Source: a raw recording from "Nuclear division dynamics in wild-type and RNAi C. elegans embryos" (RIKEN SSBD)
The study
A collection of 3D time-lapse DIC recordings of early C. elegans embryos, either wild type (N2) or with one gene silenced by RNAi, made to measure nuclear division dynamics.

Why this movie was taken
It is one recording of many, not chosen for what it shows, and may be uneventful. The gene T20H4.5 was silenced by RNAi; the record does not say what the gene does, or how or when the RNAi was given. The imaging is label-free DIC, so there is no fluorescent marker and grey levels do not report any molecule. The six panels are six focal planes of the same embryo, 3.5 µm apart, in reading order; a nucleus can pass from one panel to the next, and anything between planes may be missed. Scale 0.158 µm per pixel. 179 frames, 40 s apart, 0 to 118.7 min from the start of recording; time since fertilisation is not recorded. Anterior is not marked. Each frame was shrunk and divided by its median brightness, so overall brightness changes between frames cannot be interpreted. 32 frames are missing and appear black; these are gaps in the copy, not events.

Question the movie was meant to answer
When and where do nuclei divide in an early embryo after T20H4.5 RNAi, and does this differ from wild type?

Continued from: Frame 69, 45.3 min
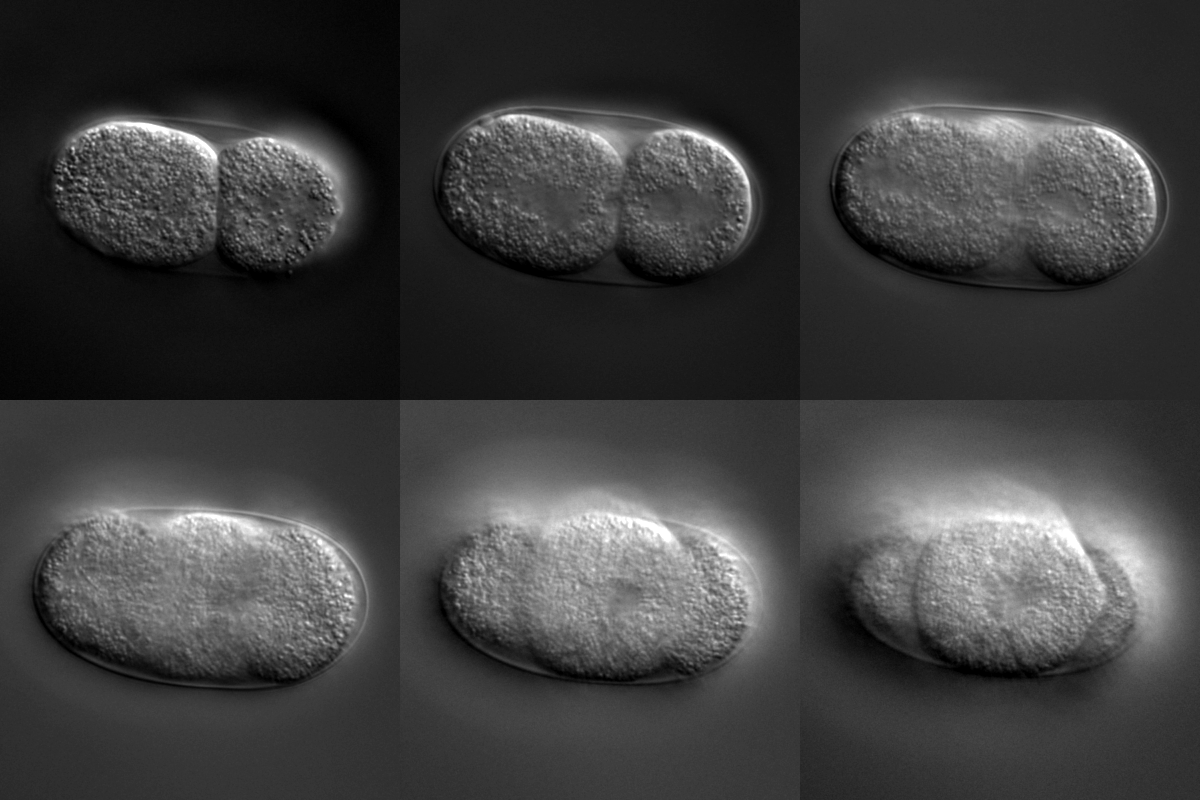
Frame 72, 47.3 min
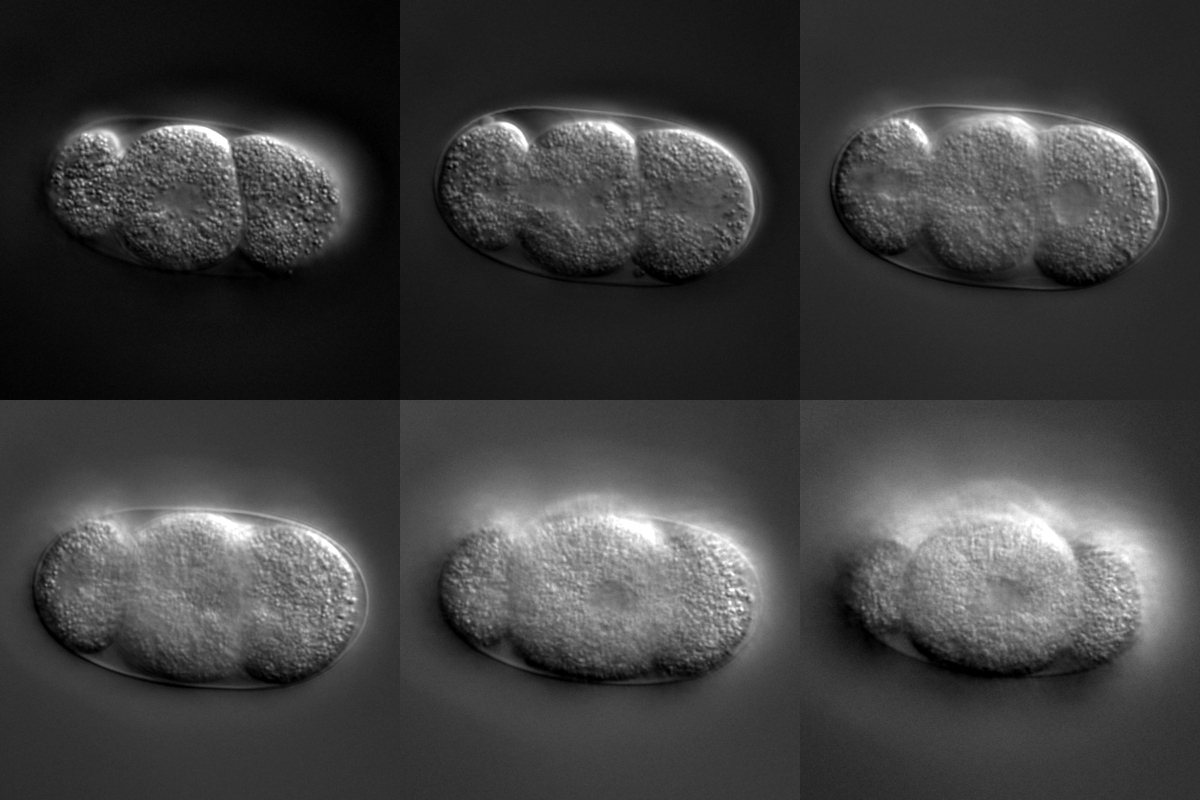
P1 has entered cytokinesis, bringing the embryo to a four-cell layout. Deep notches now separate a small posterior cell, presumably P2, from a larger cell beside ABa, presumably EMS. The unequal cut suggests the spindle was displaced posteriorly, as PAR-dependent cortical pulling does in wild type, and supports the tilted longitudinal spindle inferred earlier. In at least one shallow plane, granule-poor cytoplasm still joins the pair between the notches, so the ring has probably not closed.

P1's elongation has pushed the EMS–ABa contact further anteriorly, compressing ABa against its pole. EMS lies shallow and ABp lies across it at depth, giving the wild-type rhomboid seen from the presumed ventral side. EMS has a central clear area that is probably a spindle-pole or re-forming nuclear region. ABa's nucleus is rounder and better defined, and ABp keeps its own clear centre, making furrow regression between them unlikely.

P1's furrow trails AB's by about 4–6 min, its onset falling in a gap in the recording. Wild-type embryos of the collection show about 2–3 min, so the lag is stretched while order and geometry look normal.

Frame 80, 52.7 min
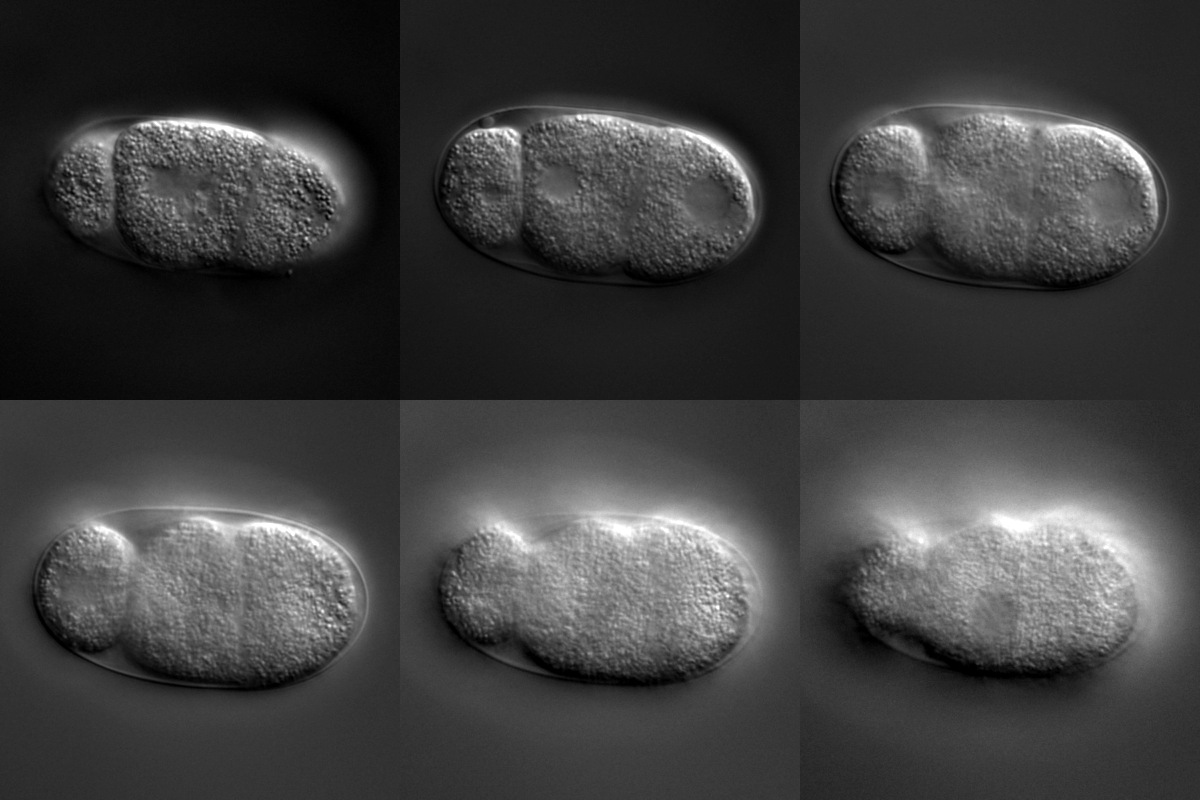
P1 has completed cytokinesis as far as these planes show, and all four cells are in interphase with nuclei re-forming. The granule-poor bridge between P2 and EMS persisted in one plane at 48.0 min. A clean boundary spanned the shallowest plane by 49.3, and by 52.7 the adjacent plane is partitioned too, consistent with the ring closing.

P2 now has a small round nucleus near its centre. EMS has one close to the new P2 contact, and ABp's is clear at depth. ABa's nucleus has enlarged and shifted toward the anterior pole, probably through nuclear import and microtubule-based positioning.

The cells have also flattened together: the rounded EMS and ABa have lost most of the notch between them, and ABp's bulge has spread anteriorly over ABa. Falling cortical tension after mitosis, with cadherin adhesion, probably drives this. Known P2–EMS signalling depends on their contact, now established, but is invisible here. The four-cell layout still looks wild-type.

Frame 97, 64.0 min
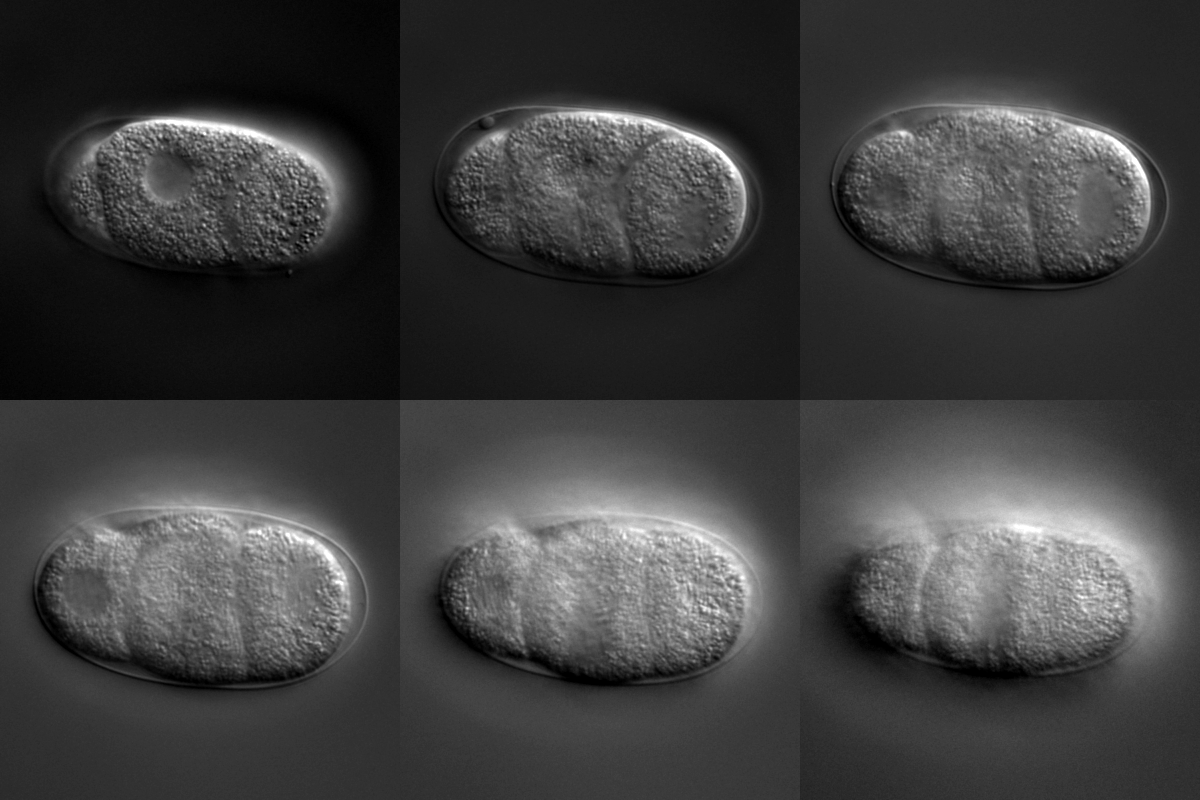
The four cells have spent this interval in interphase, spreading against one another while their nuclei grow, and no cell has cleaved. EMS has flattened onto ABa, and their contact sharpens from about 58.7 min as the outer notch fades. EMS also spreads over P2 in the shallowest plane, and P2's deep boundary with ABp now reads as a smooth arc. Cadherin adhesion outcompeting relaxed interphase cortical tension would explain this compaction.

The nuclei shift in depth as well. EMS's enlarges and moves to the shallowest plane, while P2's and ABa's sink deeper, probably pulled by centrosomal microtubules. ABa's nucleus is now large, oval and softer-edged, and ABp's clear zone is drawn out transversely, so the AB cells may be nearing mitosis, but no spindle is resolved. EMS and P2 keep rounder nuclei, consistent with their later wild-type division.

Some 22 min after AB's furrow, neither AB daughter has cleaved. In four wild-type embryos of this collection ABa furrowed 14–15 min after AB, so this interphase is clearly lengthened.

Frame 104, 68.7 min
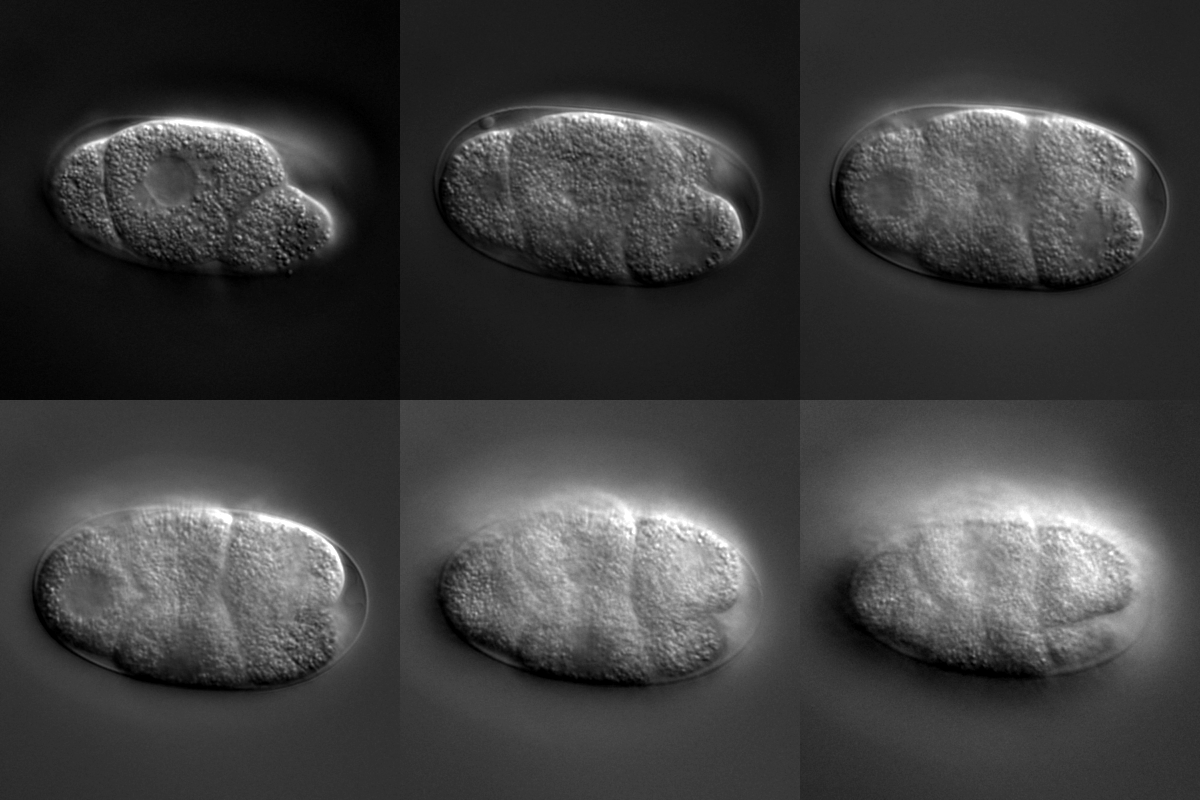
ABa has gone through mitosis and is now dividing, its sister ABp looks close behind, and EMS and P2 remain in interphase or prophase. ABa's nucleus had faded by about 65.4 min and was lost by 66.7, as its anterior cortex flattened and dimpled. The dimple deepened quickly from 67.4 min into a notch between two lobes, presumably ABal and ABar. The cleft runs roughly along the long axis, so the spindle was probably transverse, as in wild type. It was also tilted in depth: one lobe dominates the shallow planes, the other the deep ones. Full ring closure is not established.

ABp bulges sideways against ABa in the deep planes, probably through mitotic rounding or spindle elongation. No ABp furrow is resolved.

EMS and P2 keep round nuclei, preserving the wild-type order. Successive furrows in the zygote, AB and ABa appear roughly 25 min apart, against 13–15 min in four wild-type embryos of this collection. A second T20H4.5 RNAi embryo shows about 21 min, so the slowing recurs. The recordings were made on different days and give no temperature, so cooling is not excluded.

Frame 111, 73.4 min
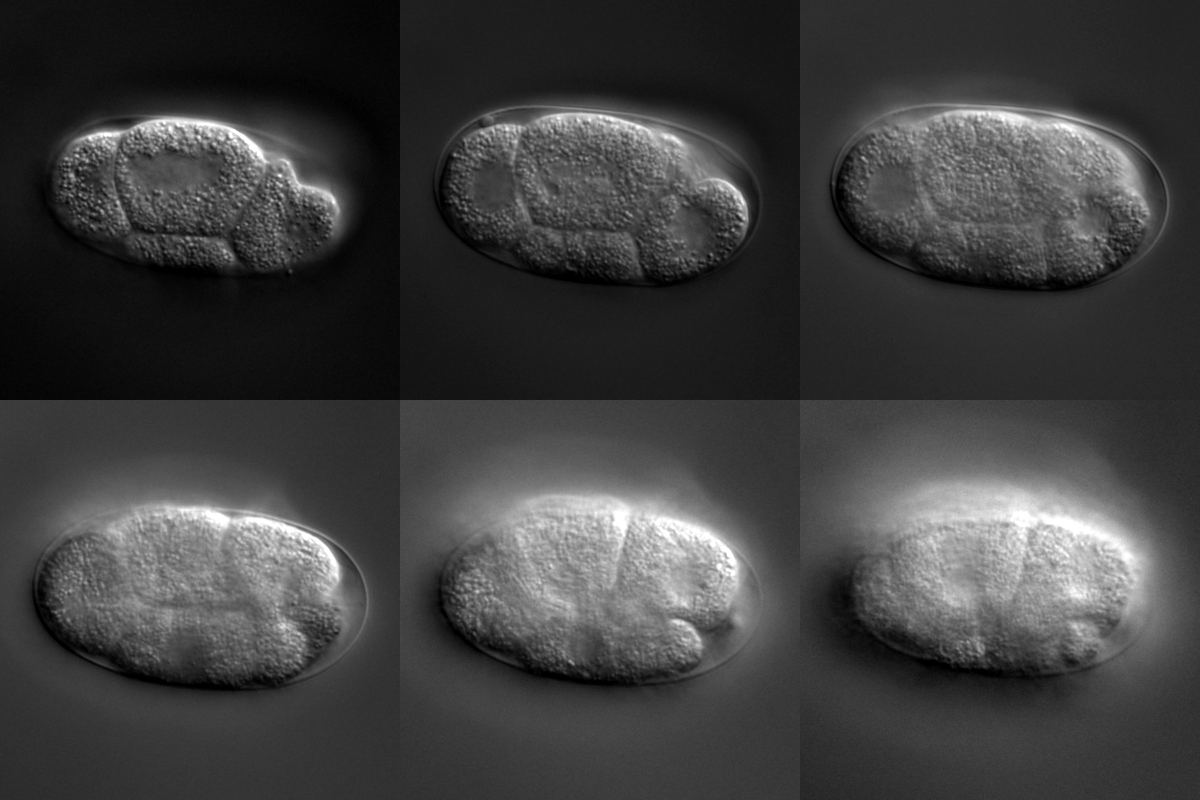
ABp has now divided, or is at least well into cytokinesis, and EMS appears to be entering mitosis. From about 70.0 min a flattened cell wedges in beside EMS in the shallow planes, sharply bounded by 70.7. It is probably one ABp daughter, spreading ventrally past EMS. A longitudinal boundary at mid-depth by 72–73 min suggests its sister lies on the opposite, deeper side, as expected from a tilted left–right spindle. Complete ring closure is unproven.

EMS's round nucleus has become a broad, transversely unbounded-looking clear area with a ragged edge, elongated along the embryo's axis. That suggests envelope breakdown or a forming spindle, although chromosomes cannot be seen. P2 still has a distinct nucleus and has spread into the shallowest plane, so it trails EMS, the wild-type order.

ABa's shallow daughter has a clear centre, probably a re-forming nucleus. Its anterior cortex bulges into the eggshell space, perhaps from contractility persisting after cytokinesis. Division order and layout still look normal.

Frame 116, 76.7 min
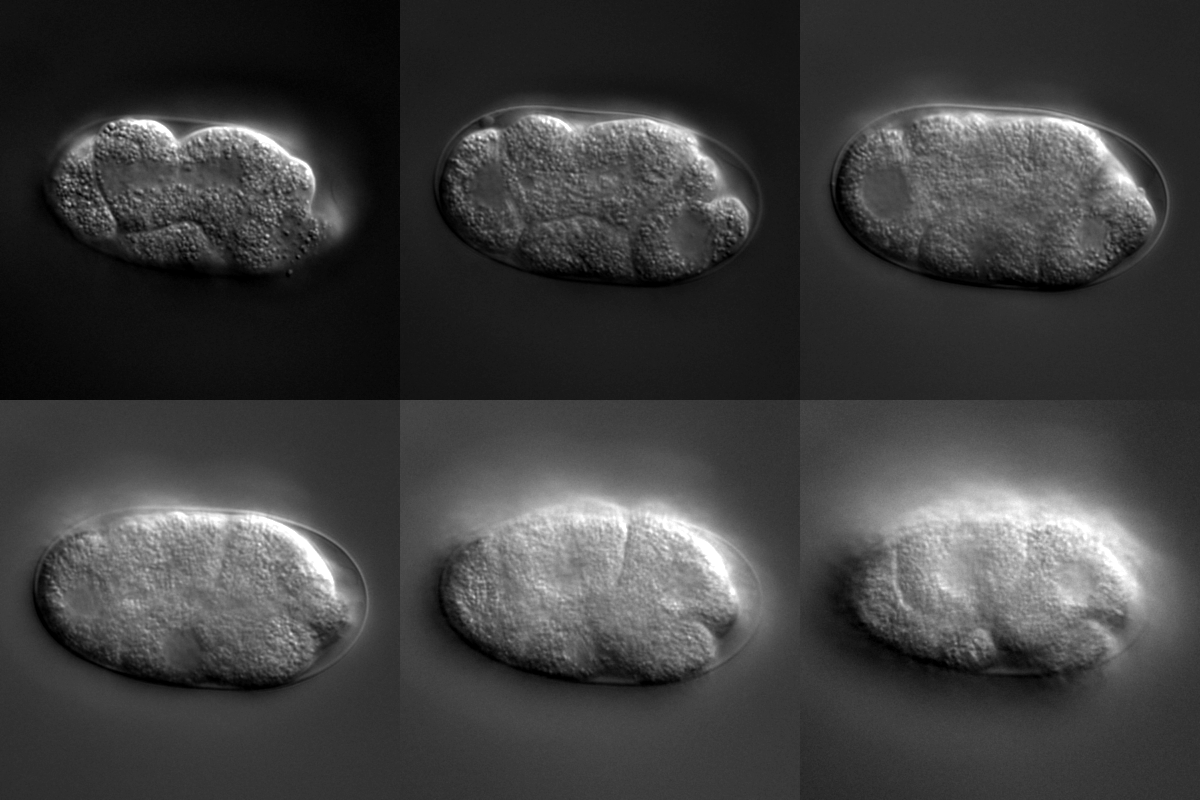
EMS has moved from mitosis into cytokinesis, probably beginning to separate an anterior MS from a smaller posterior E. Its granule-poor zone stretched along the embryo's axis through 74.7 min, as expected when the spindle lengthens in anaphase. EMS extended over P2 and toward the anterior AB daughter, whose oblique contact with it is lost from the shallow plane. A dent appeared on EMS's outer side at 75.4 and deepened into a clear notch by 76.7, though granule-free cytoplasm still crosses beneath it, so the ring has not closed.

The longitudinal axis and posteriorly offset furrow fit wild type, where Wnt and Src signals from P2 orient the EMS spindle. That signalling thus looks intact, though it is only inferred here. The presumed ABp daughter has domed into EMS's opposite side, so ingression is one-sided so far.

P2 keeps a distinct, round nucleus and remains last. EMS's furrow trails ABa's by about 8 min, against roughly 3–5 min in three wild-type embryos of the collection, so this lag is stretched like the earlier intervals.

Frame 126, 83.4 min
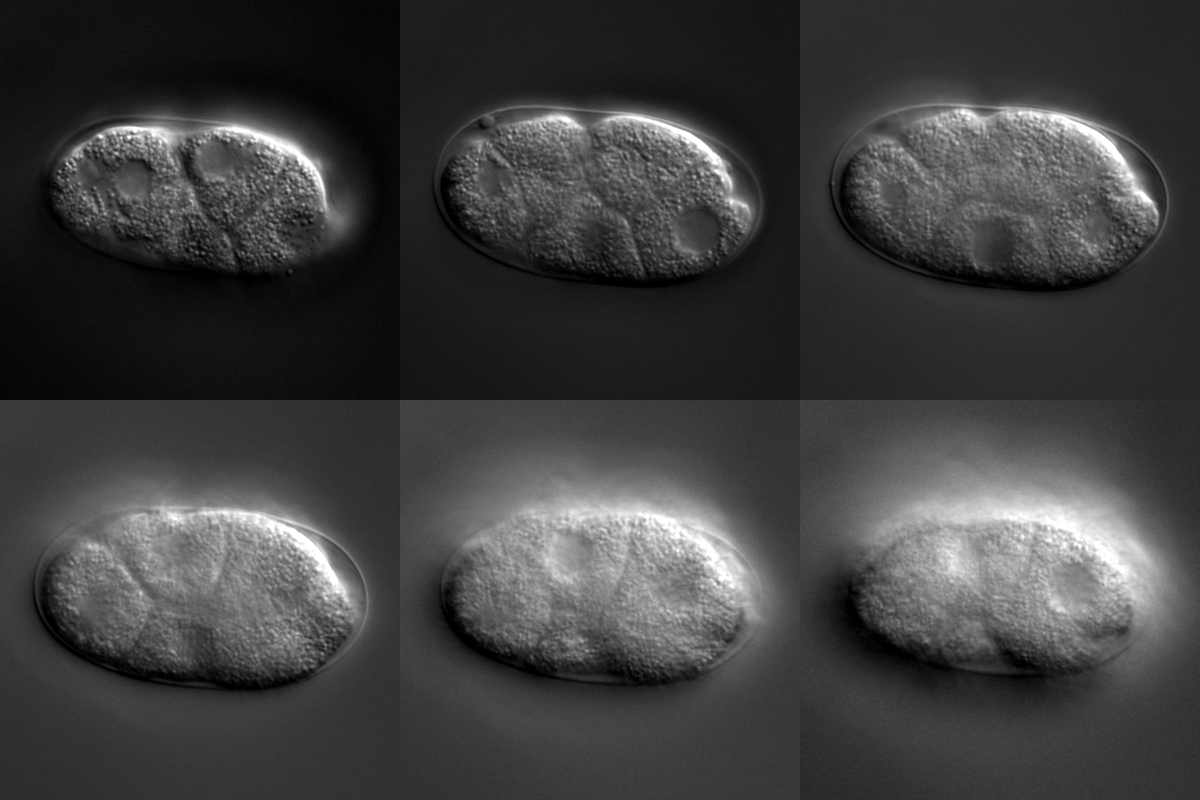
EMS has divided, leaving P2 as the only member of the former four-cell stage not seen to cleave. The outer notch cut rapidly inward and by about 80 min a boundary reached the ABp daughter on EMS's other side, consistent with a contractile ring closing mainly from the free surface. By 83.4 min each product, presumably E beside P2 and MS toward the anterior, has a round, granule-poor nucleus in the shallowest plane, so both have probably left mitosis. MS and E have also flattened together, narrowing their notch.

The four AB granddaughters now show distinct nuclei at different depths, supporting the two tilted divisions inferred earlier and completed ABp cleavage. They are in interphase.

P2 has become more rounded, with a sharp convex border at mid-depth, while its nucleus has shrunk and blurred. This suggests prophase or envelope breakdown, though nuclear movement between planes could contribute. P2 still shows no furrow some 8 min after EMS's began, preserving the wild-type order, perhaps with a stretched delay.

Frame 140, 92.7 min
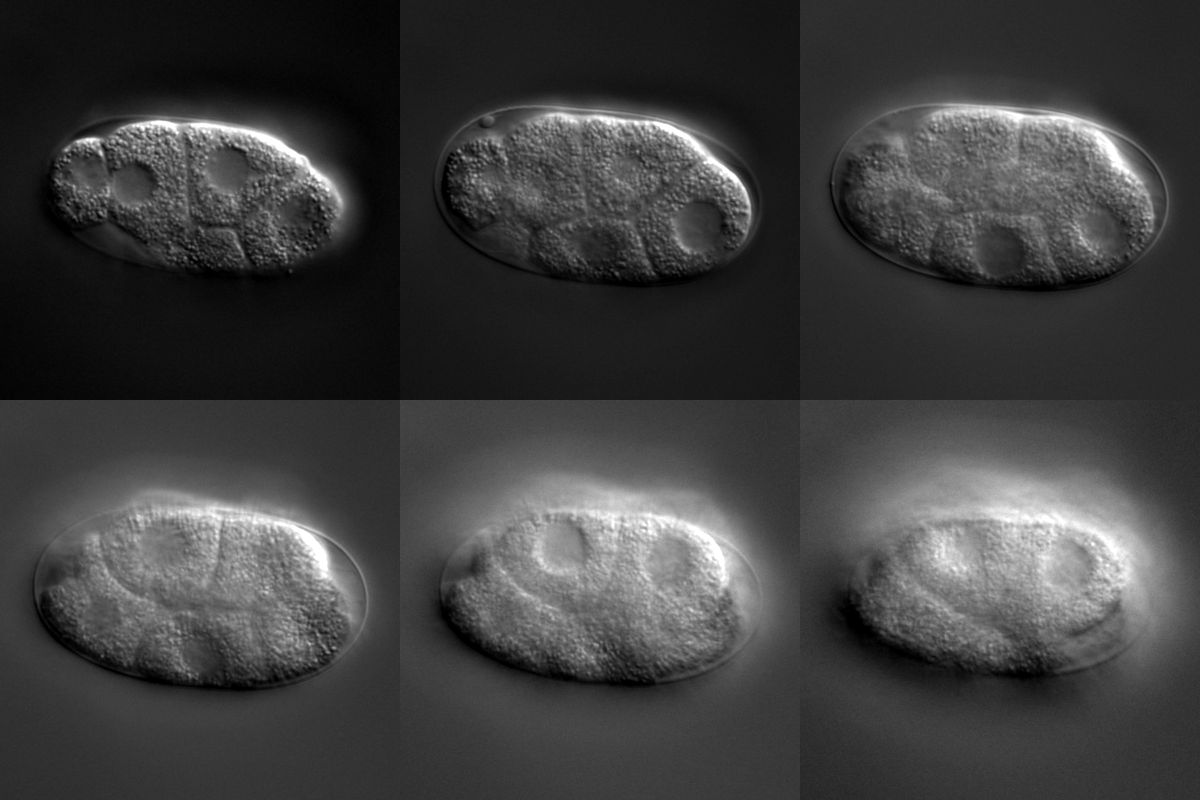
P2 has divided, probably bringing the embryo to its eight-cell stage. Between 84.7 and 86.7 min a small posterior cell becomes sharply partitioned from E in the shallowest plane, while a larger partner remains beneath it. By 92.7 the deeper cell's border has swept into a long arc under the neighbouring AB cell. This fits a spindle tilted through depth, producing P3 ventrally and a larger C dorsally. P3 now has its own smooth nucleus, so mitotic exit is likely, although ring closure cannot be followed between planes.

The other cells appear to be in interphase: E, MS and the AB granddaughters have larger, crisper nuclei, presumably through continuing nuclear import. MS and E have closed their outer notch into a straight contact, and the anterior cortical bulges have subsided, consistent with adhesion and relaxed post-mitotic tension.

P2 cleaved roughly 10 min after EMS's furrow appeared, keeping the wild-type order. No AB granddaughter has divided about 25 min after ABa's furrow, whereas in the collection's wild-type embryos they do so after 14–16 min.

